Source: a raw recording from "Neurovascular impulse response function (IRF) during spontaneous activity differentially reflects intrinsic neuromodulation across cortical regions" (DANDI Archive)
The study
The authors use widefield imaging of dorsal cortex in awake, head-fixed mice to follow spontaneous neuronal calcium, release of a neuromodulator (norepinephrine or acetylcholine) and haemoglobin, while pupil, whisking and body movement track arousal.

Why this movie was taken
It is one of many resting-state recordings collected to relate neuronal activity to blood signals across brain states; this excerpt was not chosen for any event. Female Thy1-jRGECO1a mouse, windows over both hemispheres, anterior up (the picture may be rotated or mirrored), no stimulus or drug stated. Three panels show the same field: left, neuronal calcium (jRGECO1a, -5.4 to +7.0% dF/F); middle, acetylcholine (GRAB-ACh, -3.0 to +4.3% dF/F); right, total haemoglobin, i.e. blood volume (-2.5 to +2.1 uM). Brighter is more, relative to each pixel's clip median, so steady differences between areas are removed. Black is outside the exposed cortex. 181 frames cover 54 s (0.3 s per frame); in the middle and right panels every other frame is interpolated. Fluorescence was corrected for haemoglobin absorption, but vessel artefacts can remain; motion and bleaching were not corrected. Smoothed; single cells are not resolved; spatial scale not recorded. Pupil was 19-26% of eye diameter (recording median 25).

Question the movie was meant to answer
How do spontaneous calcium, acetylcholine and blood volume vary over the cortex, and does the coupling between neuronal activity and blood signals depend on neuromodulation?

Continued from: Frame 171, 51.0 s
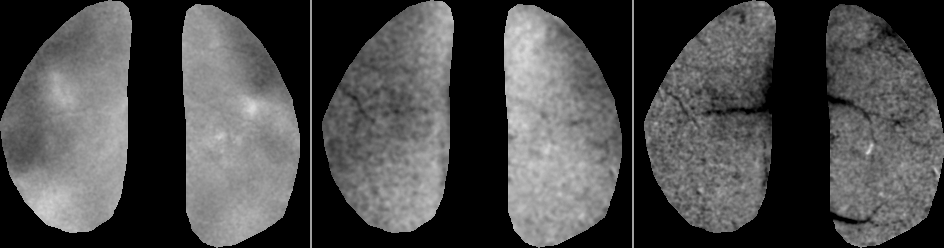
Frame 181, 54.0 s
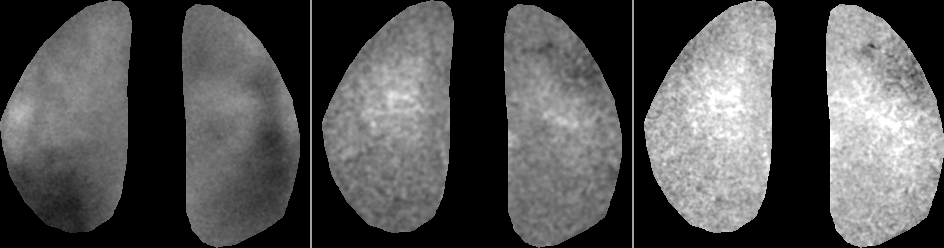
Pyramidal populations swing from a deep, mostly one-sided silence into an abrupt, broad rebound, then quieten again. Anterolateral cortex in one hemisphere begins shutting down by 51.6 s and is profoundly quiet at 52.2–52.5 s, while at 52.5 s its posterolateral neighbour and two patches opposite fire, suggesting regional loss of drive or recruited inhibition. Only 0.3 s later, at 52.8 s, calcium is high across medial cortex on both sides, with an intense mid-cortical burst opposite that silence, and this continues at 53.1 s. Far-lateral cortex on both sides joins by 53.7 s as the mid-cortical burst fades, and at 54.0 s posterior cortex on both sides is quiet, reaching into posterolateral cortex on one side and lateral cortex on the other.

Blood volume over the silenced anterolateral site dips slightly below the rest of cortex at 52.8 s, possibly a response to its quiet. It then becomes broadly high by 54.0 s, in a pattern that closely resembles the calcium of 52.8–53.1 s, plausibly a delayed response; its persistence cannot be tested because the excerpt ends. Acetylcholine, low until about 52.2 s and near median at 52.8 s, rises by 53.4 s after the rebound, perhaps through renewed release, but its patches at 54.0 s match blood volume, so residual absorption is likely.

The 51.0 s acetylcholine jump, vessel darkening and bright vessel segment all vanish by 51.6 s, consistent with a brief movement.

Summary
Pyramidal populations across dorsal cortex generate activity on their own, as regional bursts and troughs that change within about 0.3 s. Troughs here mean calcium below each site's median, not proven silence. Homologous areas usually act together, as in the paired far-lateral surges at 1.8, 22.8 and 50.7 s and the paired anterolateral bursts at 23.1, 26.1 and 45.3–45.9 s, which fits callosal or shared thalamic drive; at other times the hemispheres diverge (18.3, 30.9, 52.5 s). The most regular event is a broad rise in medial and mid cortex, with clustered foci in one hemisphere and quieter anterior cortex, which recurs every few seconds (8.1, 12.9–14.1, 19.8, 24.0, 29.7, 35.4, 39.0, 46.2, 52.8 s). Acetylcholine usually jumps within about 0.6 s of it.

Acetylcholine is broader and more uniform than calcium, as expected of diffuse basal forebrain input. It peaks near 4.2, 8.4, 13.2 (the highest), 19.8, 24.0, 30.0, 33.0 and 46.2–46.8 s, and is low near 12.0, 22.2–23.4 (the deepest), 31.8, 34.8, 41.4 and 48.6 s. Blood volume also changes broadly within a second or so, with clear local rises over both anterolateral sites. The small pupil fits fairly quiet wakefulness, with intermittent small body movements in the accelerometer record.

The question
Partly. Calcium is strongly regional, whereas acetylcholine and blood volume are broader. Coupling of activity to blood volume is present: once each hemisphere's mean is removed and vessels and midline are left out, local calcium predicts local blood volume best about 0.9 s later (r about 0.36, against at most 0.08 when the timing is scrambled). It is clearest after anterolateral bursts (24.0, 27.0, 45.6–46.8, 48.6 s), appears as matching patterns at 33.0 and 54.0 s, and is weak after far-lateral bursts (1.8, 22.8, 50.7 s). Two other recordings, one from this mouse, show the same coupling at similar delays. Whether acetylcholine changes it is not answered: here it is equally strong with acetylcholine above or below its median, but 54 s is too short to exclude an effect. Local acetylcholine also shares much of its pattern with local blood volume (r about 0.5–0.6) and carries vessel imprints, so the two are not cleanly separated. They do part at 5.4, 12.0 and 15.9 s, so some acetylcholine change is probably real.

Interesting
First, broad calcium rises, acetylcholine jumps and darkening of midline vessels tend to come together (19.8, 24.0, 30.0, 35.4, 39.0, 46.2, 51.0 s). Acetylcholine follows recorded body movement loosely here and more closely in another recording of this mouse, where the same combination falls in periods of more movement. That suggests brief movement with cholinergic arousal; in other work cholinergic axons across dorsal cortex share such a signal (PMC10238096). But movement could also create part of the signal: vessels reverse contrast, and they darken without an acetylcholine rise at 16.8 and 48.6 s. Image registration, finely aligned movement traces and an acetylcholine-insensitive sensor would separate these.

Second, mirrored activity breaks within one or two frames (47.7 to 48.0 s), which could mean that callosal or thalamic coupling is gated; in other work callosal coupling of barrel cortices weakens during whisking (PMC8253780). I am fairly confident of the switching, not its cause. Recording thalamus on both sides while silencing callosal axons would separate the two routes.

Third, a state with active anterolateral and quiet far-lateral cortex recurs (7.5–7.8, 15.9, 27.9, 43.5, 44.7 s), but no more often than chance overlap would give, and the two areas are not anticorrelated over the clip, so competition between them is not supported. Their blood responses differ, though: anterolateral bursts are followed by much larger local rises. That may be a real regional difference or an effect of the window edge, and evoked activity of matched size at both sites would test it.

